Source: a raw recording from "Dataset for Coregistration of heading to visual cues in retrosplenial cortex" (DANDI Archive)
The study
The authors use two-photon calcium imaging in awake, head-fixed mice to ask how retrosplenial cortex aligns the sense of heading with visual landmarks. The mouse stands in an air-floated circular chamber with visual cues on its wall. A motor turns the chamber and the mouse walks along with the floor, so its heading relative to the cues changed while its head stays still.

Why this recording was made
It is one of many, covering local neurons or incoming axons, light and dark, and different cue sets. In this session the wall cues were swapped between recordings; this one is labelled stars. Female mouse SKKS090 expresses GCaMP6s (brighter when a neuron fires) in excitatory neurons (Slc17a7-Cre); cell bodies and neuropil are imaged. One grey fluorescence panel, 1.82 µm per pixel, about 690 µm wide. The excerpt lasts 53.7 s, 180 frames about 0.3 s apart, each averaging 3 raw frames, lightly smoothed, with fixed contrast and no motion or bleaching correction. The chamber is still until 3.8 s, then turns at about 20 degrees/s from 3.9 s to the end, returning to the starting heading at 22.1 and 40.0 s. Lighting was not recorded; the chamber is not visible.

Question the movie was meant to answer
Does fluorescence in individual cells or neuropil change with chamber movement or heading, and if so, where and when?

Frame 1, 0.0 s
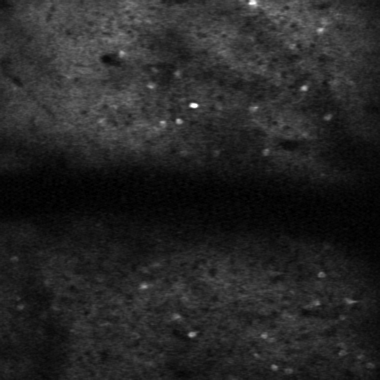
This is retrosplenial cortex in an awake mouse, where excitatory neurons combine visual landmark input with self-motion and head-direction signals that, from other work, arrive largely by way of the anterior thalamus and neighbouring cortex. When one of these neurons fires, calcium enters through voltage-gated channels and binds GCaMP6s, which brightens within a few hundred milliseconds and fades over a second or more, so each signal is a smeared record of recent spiking. Turning the chamber will test whether cells fire at particular headings, in which case they should brighten again on each roughly 18 s lap, or respond to movement itself.

At present the chamber is still and the network looks sparsely active. A few dozen somata stand out from a diffuse neuropil of dendrites and axons, and one is far brighter than its neighbours, either firing strongly or carrying unusually high resting GCaMP; a single frame cannot say which. Several dimmer somata form rings, as expected when the indicator is kept out of the nucleus. Small dark gaps are probably vessels in cross-section or quiet somata. The broad dark band separating two territories of tissue is probably the midline with its overlying sagittal sinus, which would place both hemispheres in view.

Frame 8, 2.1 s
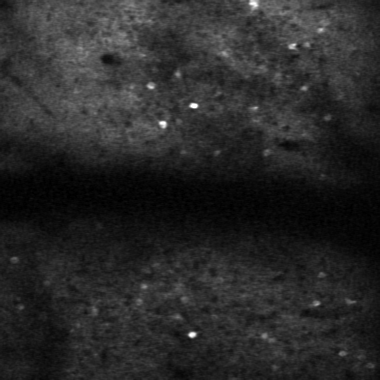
With the chamber still, individual retrosplenial neurons are already firing on their own schedules, so this activity cannot be driven by rotation. One soma in the brighter hemisphere, away from the midline, is lit within 0.3 s and still bright at 2.1 s, as expected for a burst of spikes loading GCaMP6s with calcium. A second, near the brightest cell, climbs mainly from 1.5 s, while its neighbour about 30 µm away fades over the first second or so, probably clearing calcium after earlier spikes. Opposite changes so close together argue against tissue motion or a shared arousal signal as their cause. A cell across the midline also brightens early and stays bright.

Whether these cells respond to the fixed heading, small body movements or ongoing internal activity is unknown. The brightest soma stays near the display limit, which fits either sustained firing or high resting fluorescence. The neuropil flickers by a few per cent and has brightened by about 6 to 10% in both hemispheres by 2.1 s, so a weak shared signal, or a slight depth change, runs underneath the cell-specific firing before any rotation.

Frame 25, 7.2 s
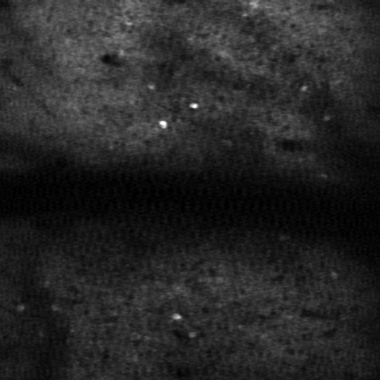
As the chamber starts to turn, retrosplenial neurons change which cells are active rather than rising together. The bright neuron across the midline largely holds its signal through 3.9 s, then dims by 4.8 s and is faint by 7.2 s, a decline compatible with reduced firing and GCaMP6s releasing calcium. A soma in the brighter hemisphere weakens over the same period. A small cell beside the midline brightens by 4.8 s and fades by 7.2 s, when another soma across the midline, close to the fading one, is clearly brighter, about 65 degrees into the turn.

Such a sequence would suit neurons tuned to different headings, but movement onset, walking or ongoing activity could produce it too, and several cells had already faded by 3.0 s, before rotation. Two very bright somata stay lit throughout, so they show no clear heading preference yet. The neuropil does not step up at movement onset. It is already raised at 3.0 s, stays raised in both hemispheres until about 6.6 s and loses close to 10% by 7.2 s, as expected if a shared drive around movement onset wanes, or if focus shifts slightly. Many weak somata are also less distinct at 7.2 s. Recurrence on later laps will be the test.

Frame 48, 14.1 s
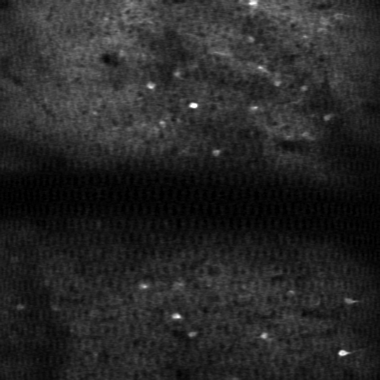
Activity in retrosplenial cortex keeps passing from one set of neurons to another as the chamber turns from about 65 to 205 degrees. One of the two very bright somata near each other declines slowly through 8.4 s, dims clearly by 9.6 s and stays faint from 10.8 s, so its brightness was mostly calcium from firing rather than resting indicator. Its neighbour stays bright apart from a dip around 12.0 s.

A cell that was dim from 7.2 to 9.6 s brightens by 10.8 s and persists, while one beside the farther dark gap, away from the midline, climbs from 10.2 s, peaks near 11.7 s and is faint by 14.1 s. Across the midline, a soma switches on at 12.6 s, at about 172 degrees of turn, and becomes very bright by 14.1 s, probably a burst, with calcium also visible in an attached neurite.

These staggered onsets in both hemispheres fit heading tuning better than one shared movement response, but ongoing activity remains possible. The neuropil keeps falling until about 10.5 s and recovers abruptly at 10.8 s as the tissue moves about 1 to 2 µm, so that step is probably partly focus. Fine processes appearing at 14.1 s could be active dendrites or a slight focus shift.

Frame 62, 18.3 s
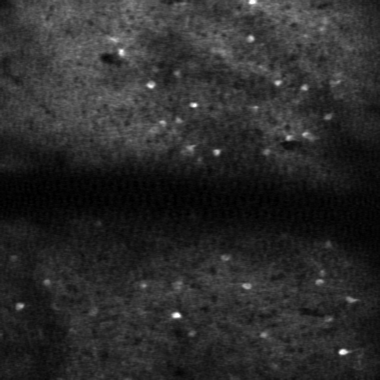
Retrosplenial neurons in both hemispheres join a shared rise in activity at the end of this interval, after about 3 s in which few new cells appear. Until 16.8 s the main change is decline: a soma to one side of the brightest cell fades by 15.6 s, and one across the midline dims. Several somata brighten by 17.7 s, and many more by 18.3 s, including cells beside both dark gaps, near the midline and across it, around 275 to 290 degrees of turn.

Such near-synchrony suggests a common input, perhaps a walking or arousal change or a salient cue, and weakens my staggered-tuning reading. Neuropil also looks slightly brighter at 18.3 s. A small tissue shift could reveal some somata, but the brightest cell dims slightly while others rise, so a uniform brightness change cannot explain it. The neurite-bearing cell stays bright throughout, implying sustained firing. Recurrence near 36 s would favour heading.

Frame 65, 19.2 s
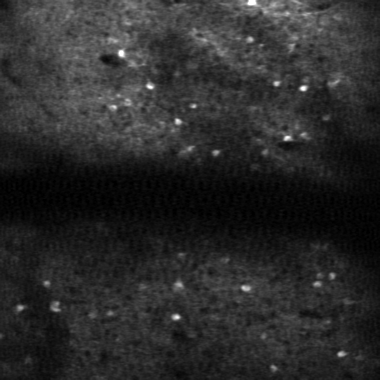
Retrosplenial cortex swaps part of its visible set of cells within 0.9 s, at about 290 to 305 degrees of turn, but brain movement probably accounts for much of it. Near the midline, one soma brightens through 18.6 and 18.9 s while its neighbour about 30 µm away fades. By 18.9 s, a small cluster farther from the midline and several somata across it, one ring-shaped, become distinct, as expected if spiking loads GCaMP6s with calcium. The neurite-bearing cell dims along with its process, and the soma that was brightest at the start loses about 40% of its signal.

The tissue slides by about 2 µm over this interval, and fine processes sharpen at the field edge. Several somata fade almost together, fast for GCaMP6s clearance, so an accompanying depth shift, perhaps from walking or a posture change, could hide some cells and reveal others. The neuropil is about 10% brighter than before 18.3 s in both hemispheres. This makes the near-synchronous rise at 18.3 s less secure as evidence of common input. Several bright somata persist through the shift, so not every signal depends on focus.

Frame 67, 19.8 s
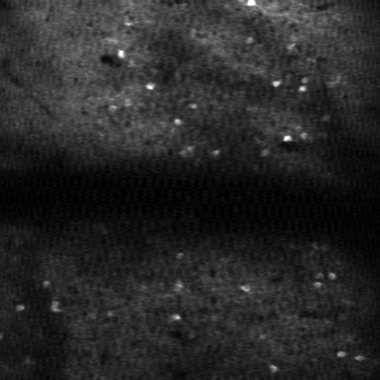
A few retrosplenial neurons become visible while many others dim, at about 305 to 315 degrees of turn. Near the field edge across the midline, a soma barely visible at 19.2 s is distinct by 19.5 s and still so at 19.8 s, beside a neighbour that dims slightly. In the other hemisphere, a cell far from the midline also emerges by 19.5 s, a small soma brightens next to one that weakens, and the cell beside the midline-side dark gap strengthens. These local contrasts could be new spiking in individual cells.

Focus is an equally good explanation, because the tissue is now displaced furthest, about 3 µm from its position at 18.3 s, and the soma that was brightest at the start stays dim. Several somata across the midline and some near it lose signal within 0.6 s, as expected if firing slows and GCaMP6s begins to release calcium, but fine processes also blur and small vessel-like gaps change shape. The neuropil dims by nearly 10% rather than rising, giving no sign of a sustained shared drive after 18.3 s. Whether the new cells prefer this heading depends on their brightening again near 37 to 38 s.

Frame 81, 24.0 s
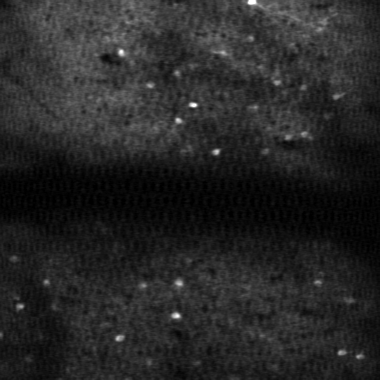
Retrosplenial activity passes to another partly overlapping set of cells as the chamber completes its first lap at 22.1 s and turns about 40 degrees into the second. In the brighter hemisphere, the soma that was brightest at the start regains its signal, more than doubling between 19.8 and 20.4 s as the tissue slides back. Its dimming over the previous second was therefore mostly loss of focus, and it stays bright through 24.0 s, so it is either firing steadily or rich in indicator. A neighbour about 40 µm away peaks near 23.4 s, and a soma beside the midline strengthens by 21.3 s.

Across the midline, one cell rises by 20.4 s, another dims and then recovers after 22 s, and a third becomes distinct by 23.7 s. The soma by the dark gap near the midline fades by 21.3 s. The staggered, opposing changes after 21 s, when the tissue is nearly still, favour cell-specific firing over one shared drive, and the neuropil shows no sustained rise. Sharper processes at 24.0 s may reflect dendritic calcium or slight refocusing. Heading tuning remains unproven until individual cells repeat their timing.

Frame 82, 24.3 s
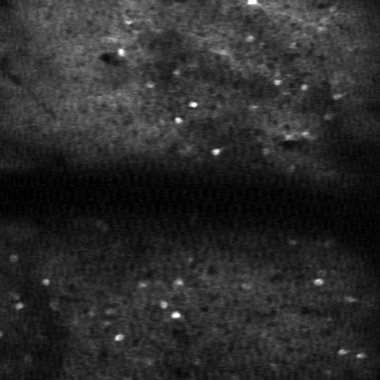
Retrosplenial cortex probably shifts slightly in depth as the chamber passes about 45 degrees into its second lap, with some real firing changes mixed in. Within 0.3 s, faint somata emerge in both hemispheres, including several ring-shaped ones across the midline, as expected when cells with little calcium come into focus and their indicator-free nuclei are resolved. Small dark profiles and a thin vessel-like line also sharpen, which spiking cannot explain.

The best candidate for new firing lies across the midline: a soma about 30 µm from a steadily bright cell goes from undetectable to clearly bright. A burst could load GCaMP6s this quickly, but so could the soma entering the focal plane. Another cell nearer the field edge brightens. The neuropil gains about 12% in the same 0.3 s in both hemispheres, together with finer texture, so this is a field-wide event: refocusing, perhaps with a brief shared drive. Refocusing now looks the likelier reason for the sharper processes at 24.0 s. Persistence and then decay would support spiking in the new cell.

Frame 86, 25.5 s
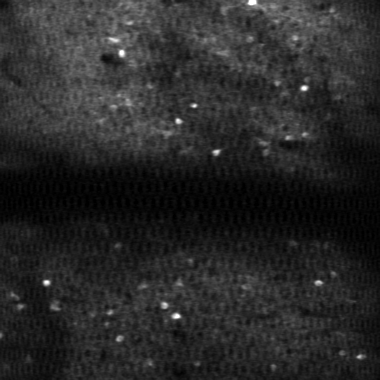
Individual retrosplenial neurons change their firing in opposite directions as the chamber turns from about 45 to 70 degrees of the second lap. In the brighter hemisphere, one soma climbs steadily to 25.2 s and stays bright, as expected if repeated spikes load GCaMP6s faster than calcium is cleared, while a neighbour about 50 µm away fades. An elongated profile beside the farther dark gap also brightens, mostly by 25.2 s.

Across the midline, one cell strengthens and two fade over about a second, probably after firing slowed; one of these sits about 35 µm from a soma that stays bright. These graded, locally opposed changes fit spiking better than the abrupt appearances at 24.3 s. Still, the tissue moves about 2 µm and some ring-shaped somata and fine processes fade, so focus contributes.

A patch of fine puncta emerges in the brighter hemisphere, possibly active dendrites, without a general neuropil rise. Lap-to-lap recurrence remains unproven.

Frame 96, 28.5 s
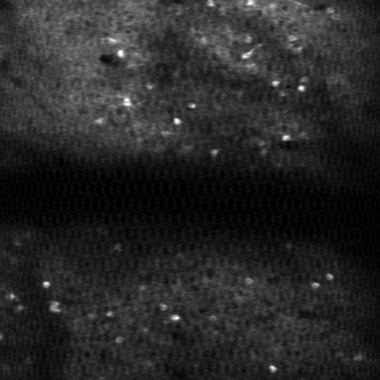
Retrosplenial neurons keep changing their firing individually as the chamber turns from about 70 to 130 degrees of the second lap, then several brighten together. In the brighter hemisphere, a faint soma rises by 26.1 s and stays bright, probably through continued spiking, while a neighbour about 50 µm away shows no matching rise. Another cell, closer to the midline, dims until 27.0 s and recovers by 27.6 s. Across the midline, a soma near the field edge fades while two others strengthen from about 27.9 s.

By 28.5 s, a soma with an attached process, a small cluster and a soma beside the dark gap near the midline brighten abruptly, while a bright cell at the midline border and the soma that was brightest at the start dim. Bursts could do this, but the tissue shifts about 3 µm and a ring-shaped soma sharpens, so refocusing probably contributes. The gap-side cell and several others that light up here also did so at 19.2 to 19.8 s, when the tissue slid the same way but the heading differed by about 170 degrees. That favours a shared change of focus or behavioural state over heading tuning.

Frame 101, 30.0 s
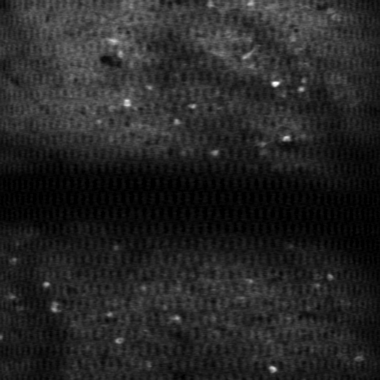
Activity in many retrosplenial neurons subsides as the chamber turns from about 130 to 160 degrees of the second lap, while a few cells hold or gain calcium. In the brighter hemisphere, the soma beside the farther dark gap fades mostly by 29.4 s, and one nearer the midline fades more gradually, as expected if firing stops and GCaMP6s releases calcium. Against this trend, one soma brightens, most clearly by 30.0 s, while a neighbour about 50 µm away dims, which favours new spiking. Across the midline, a ring-shaped soma strengthens by 29.1 s and persists, and a cell near the field edge appears only at 30.0 s.

A bright cell across the midline drops sharply within 0.3 to 0.6 s, fast for GCaMP6s, and neuropil dims by nearly 10% along with fine processes, so focus is still changing. The tissue has not slid back: it remains about 3 µm out of place through 30.0 s, which can hide cells that are still active. The gap-side cell near the midline stays bright throughout this displacement without a distinct peak, so its signal may follow the shift rather than the heading.

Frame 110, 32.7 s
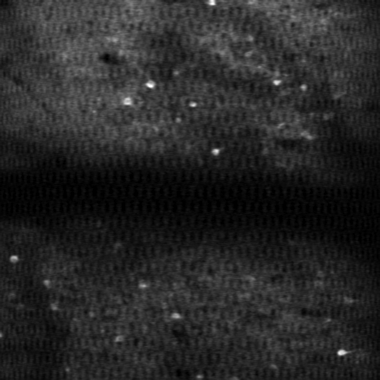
A few retrosplenial neurons switch on while others fall silent as the chamber turns from about 160 to 215 degrees of the second lap, and one offers the first hint of lap-to-lap recurrence. Across the midline, a soma emerges abruptly at 31.2 s, climbs, and is very bright with an attached neurite by 32.7 s. It is the neurite-bearing cell that switched on at 12.6 s, and its two onsets fall at about 172 and 185 degrees of turn, so heading tuning gains some support in this cell, though two laps cannot exclude coincidence.

The gap-side cell near the midline fades from 30.3 s and is mostly gone by 31.8 s as the tissue drifts back into place, so refocusing may explain its loss. In the brighter hemisphere, a dim soma rises from 31.2 s and stays bright, probably through repeated spiking, while a ring-shaped neighbour about 50 µm away dims and recovers only at 32.7 s. That recovery coincides with a tissue shift of about 2 µm and a neuropil rise of about 10% in both hemispheres, so refocusing may contribute to it and to the neurite cell's final jump.

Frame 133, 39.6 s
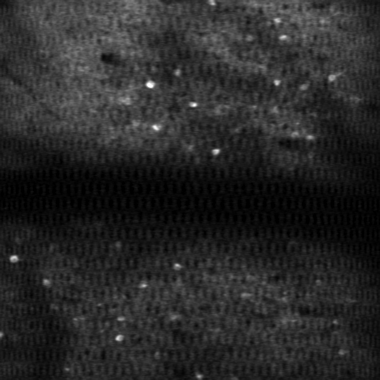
Retrosplenial neurons hand activity from cell to cell as the chamber turns from about 215 to 350 degrees of the second lap. In the brighter hemisphere, a soma beside the midline-side dark gap is bright by 33.9 s, then dims as a neighbour about 30 µm away peaks near 35.1 s. A similar handoff follows elsewhere: one soma appears at 35.1 s and fades after 36.0 s, while another about 40 µm away emerges then and strengthens markedly by 39.6 s. These staggered neighbours favour separate spiking, perhaps heading-tuned.

The neurite-bearing cell falls to about half its peak by 35 s, whereas on the first lap it was still near its peak at the equivalent time of about 17 s, so its onset recurred but its duration did not. At 36.0 s no shared brightening occurs, making behavioural state or focus likelier than heading for the 18.3 s rise. Across the midline, one soma brightens by 37.2 s and persists, but the new cells of 19.5 s do not clearly return. Several somata, one with a process, appear away from the midline at 39.6 s, too late to judge. Neuropil shows no sustained rise.

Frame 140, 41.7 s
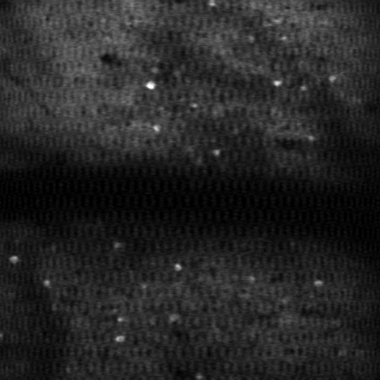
Several retrosplenial neurons fall quiet as the chamber completes its second lap at 40.0 s and turns about 35 degrees into the third. In the brighter hemisphere, a soma fades steadily from 39.6 to 41.7 s, as expected if spiking slows and GCaMP6s releases calcium, while one about 80 µm away stays bright through 41.1 s before dimming. A faint soma about 30 µm from the brightest cell emerges by 40.8 s and persists weakly.

Across the midline, one soma climbs from barely visible to clearly bright by 41.1 s and holds, probably through repeated spiking, while another fades. These graded, opposite changes favour cell-specific firing.

Of the cells that appeared at 39.6 s, the one with a process stays visible as its process fades, so it was probably active. Two others dim mostly within 0.6 s, fast for GCaMP6s, so refocusing may contribute. Lap-to-lap recurrence is not established here, and neuropil shows no collective rise.

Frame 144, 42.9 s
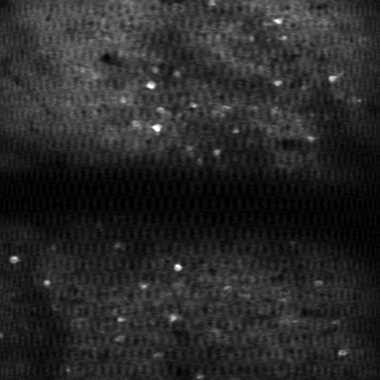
Several retrosplenial neurons in both hemispheres start or strengthen firing as the chamber turns from about 35 to 60 degrees of the third lap. In the brighter hemisphere, a soma near the midline brightens sharply by 42.0 s and stays near the display limit, as expected for a burst followed by continued spiking. It lies about 13 µm from the bright cell that dimmed near 9.6 s and is a different neuron. A soma far from the midline climbs from 42.0 s, and the process-bearing cell rises with its process by 42.3 s, while two of its neighbours dim.

Across the midline, the neurite-bearing cell switches on at 42.0 s and persists, about 140 degrees away from the heading of its two earlier main onsets, which weakens its case for a single preferred heading. Another strengthens gradually; a third fades while a cell about 35 µm away does not, which favours individual spiking over one shared drive.

Many weaker somata, some ring-shaped, become distinct by 42.9 s, so refocusing probably contributes. Weak cells also emerged near 45 degrees on lap two, but largely different ones, so this is not a repeat of the same ensemble.

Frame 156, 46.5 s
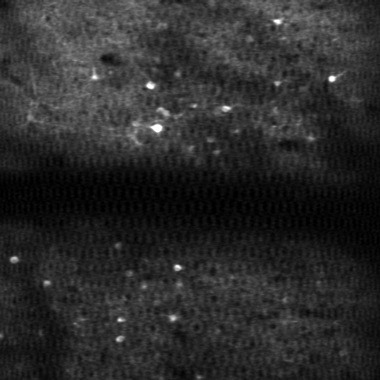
Retrosplenial neurons continue to change individually as the chamber turns from about 60 to 130 degrees of the third lap, and fine neurites become visible at the end. The very bright midline-side soma stays near the display limit throughout, as expected for sustained spiking across more than 70 degrees of heading.

Below the farther dark gap, a soma appears at 43.5 s, weakens, then brightens again from 45.3 s with a thin process, probably through renewed spiking. A soma farther along this hemisphere strengthens by 45.9 s. Across the midline, one soma peaks near 43.8 s, fades to less than half by 45.6 s and recovers by 46.5 s, two rounds of firing within one passage of headings, while another near the field edge fades by 45.3 s.

Many weak somata blur together around 44.7 s, so focus is shifting. Branched processes near the brightest soma and far from it appear mostly at 46.5 s, when neuropil is also about 10% brighter in both hemispheres than at 45.3 s; they could be calcium-filled dendrites or refocusing. The process-bearing soma that lit at this heading at 28.5 s is a different cell and does not return.

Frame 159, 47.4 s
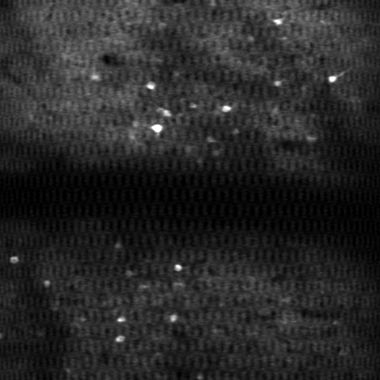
Retrosplenial neurites lose signal while most bright somata keep theirs as the chamber turns from about 130 to 150 degrees of the third lap. The curved processes beside the brightest soma and the branched one farther along this hemisphere fade over 0.9 s, and the soma below the farther dark gap dims along with its process. Thin dendrites can clear calcium faster than somata, so a brief dendritic event could be ending. But the neuropil also dims by nearly 10%, and a soma across the midline turns ring-shaped without brightening, which makes a depth shift the likelier main cause.

In a close pair of profiles near the brightest cell, one brightens by 47.1 s as its partner weakens, possibly new spiking, though refocusing could do this too.

Fine structures also appeared and faded around 28.5 to 30.0 s, at nearly the same heading, but the tissue then slid about 3 µm and other cells lit up. Here it stays within about 0.5 µm sideways, so the two episodes are not the same movement repeating with heading.

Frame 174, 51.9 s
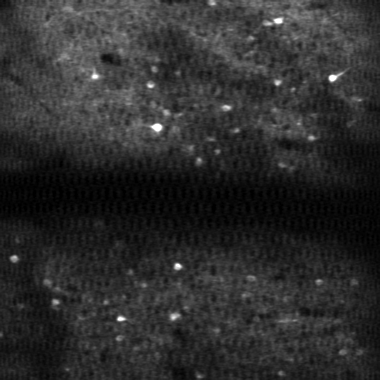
Retrosplenial neurons change activity one by one as the chamber turns from about 150 to 240 degrees of the third lap, then many fine structures appear together. The clearest event is across the midline: the neurite-bearing cell switches on again at 48.6 to 48.9 s, at about 174 to 180 degrees of turn, peaks near 49.2 s and fades slowly. It switched on at nearly this heading on both earlier laps, and the tissue moves less than 1 µm as it does, so refocusing is unlikely. Heading tuning gains support in this one cell, although it also lit near 40 degrees of this lap and this response is weaker.

In the brighter hemisphere, a soma below the farther dark gap and one of the close pair near the brightest cell weaken gradually, compatible with reduced spiking. Across the midline, one soma fades while its neighbour about 35 µm away stays bright, and two more emerge by 51.0 s and persist, probably as spikes load GCaMP6s.

At 51.9 s, the soma beneath the gap sharpens with its process, weak somata near the midline and fine neurites become distinct, and neuropil is more than 10% above its level at 50.4 s in both hemispheres. Refocusing explains this better than a shared burst. The gap-side cell of 28.5 s stays dark on this lap.

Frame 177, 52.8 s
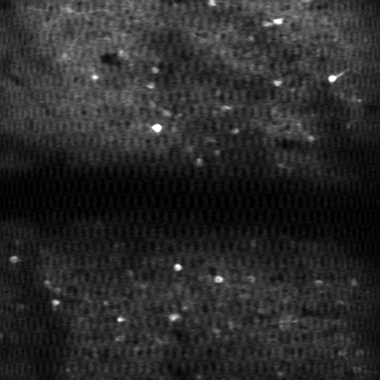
A retrosplenial neuron across the midline turns on as the chamber turns from about 240 to 255 degrees of the third lap. Its soma is indistinct at 51.9 s, visible by 52.2 s and among the brightest in its hemisphere by 52.8 s, as expected if repeated spikes load GCaMP6s with calcium. A ring-shaped neighbour about 60 µm away does not rise with it, which favours cell-specific firing, although a dark profile sharpens beside the new cell, so focus may contribute. This heading recurs near 17 and 35 s, where I noted no comparable onset, and no further lap remains to test it.

In the brighter hemisphere, a soma beside the farther dark gap emerges and persists, while one of a pair about 30 µm apart dims and its partner strengthens slightly. The process of the soma below that gap weakens, reappears and is lost, and several weak cells across the midline fade, fitting continuing depth shifts. Neuropil shows no shared rise.

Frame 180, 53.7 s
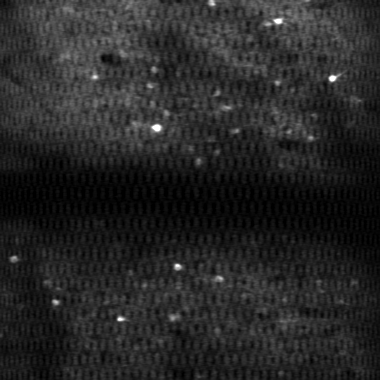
Many retrosplenial neurons lose signal together as the chamber turns from about 255 to 275 degrees of the third lap, more likely from a depth shift than from a shared fall in firing. Neuropil drops by nearly 10% in both hemispheres. Across the midline, the soma that appeared at 52.2 s loses about a third of its signal by 53.7 s, along with its ring-shaped neighbour and the dark profile beside it, so both calcium clearance and focus could contribute. Fine neurites in the brighter hemisphere fade too.

Against this trend, a soma there emerges by 53.4 s and persists while one about 40 µm away holds steady, which favours new spiking. The brightest and process-bearing somata stay near the display limit, where changes could be hidden.

Across nearly three laps, individual cells change often, and neuropil is raised around movement onset but falls within a few seconds of turning. One neurite-bearing cell switched on near 172 to 185 degrees on every lap, yet also lit elsewhere. Heading tuning remains possible but unproven in the population: most cells did not repeat, and focus shifts confound those that seemed to.

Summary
Retrosplenial excitatory neurons combine visual landmarks with self-motion and direction signals, and GCaMP6s reports their spiking as a smeared rise in calcium. At rest, individual somata already brightened and faded on separate schedules (0.0 to 3.8 s). During rotation both hemispheres kept exchanging active cells. Staggered, locally opposed changes, as at 8.4 to 14.1 s and 33.9 to 39.6 s, suggest cell-specific firing. Many cells changed together at 18.3 to 19.8, 24.3, 28.5 to 30.0, 46.5 to 47.4 and 51.9 to 53.7 s, when depth shifts probably contributed.

The set of bright somata also changed slowly. The soma brightest at 0.0 s dimmed abruptly at 19.2 s and returned by 20.4 s as the tissue slid out of place and back, so that dip was mostly focus; its later decline to near background by about 51 s was gradual. A different bright set was present from about 42 s and partly lasted to 53.7 s.

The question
This movie answers partly. Fluorescence changes in individual somata of both hemispheres throughout rotation, but also before it (0.0 to 3.0 s). Neuropil rises and falls together in both hemispheres by about 10%. It is raised from about 2 s, before rotation, stays raised until 6.6 s, then is about 12% lower from 7.2 to 10.5 s, a larger such fall than any later one. Neuropil also fell over this window in three other recordings, by about 5 to 18%, so activity around movement onset may contribute, though here the rise precedes rotation and focus also changes. Later neuropil rises are brief and mostly coincide with tissue shifts.

Heading tuning is not established. Across about 100 active somata, activity one lap apart is no more alike at the same heading than at many other headings, whereas one other mouse's recording does show such alignment. Tuning in a minority of cells, or in saturated ones, could be missed. One neurite-bearing cell switched on at nearly the same heading on all three laps (12.6, 31.2 and 48.6 to 48.9 s) but also at 42.0 s. The cells beside the dark gaps did not repeat: those lit at 11.7 and 28.5 s are different neurons.

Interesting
1. At 19.2 to 19.8 and 28.5 to 29.4 s, about 170 degrees of heading apart, the tissue slid 2 to 3 µm the same way and about 15 of the same somata brightened, while others, including the opening brightest cell, dimmed. Brain movement can therefore swap the visible population and mimic or hide tuning. I am confident of the shared displacement and moderately confident that focus is the main cause; volumetric imaging with a calcium-independent marker and body video would test it.

2. The neurite-bearing cell's three onsets, at about 172 to 185 degrees, came with less than 1 µm of tissue movement between successive frames, so they are probably real firing. Its response size and duration differed between laps, and with this many cells one such coincidence is plausible. Confidence in tuning is low to moderate; more laps and reversed rotation would decide.

3. A midline-side soma, a process-bearing soma and one across the midline were dark until about 35 s, rose between 36 and 45 s, and stayed bright to 53.7 s, through more than half a lap. They may fire persistently regardless of heading, or have drifted into focus, since the neuropil texture also changes gradually. High resting indicator alone does not explain them. Targeted electrophysiology and depth-matched registration would separate these.

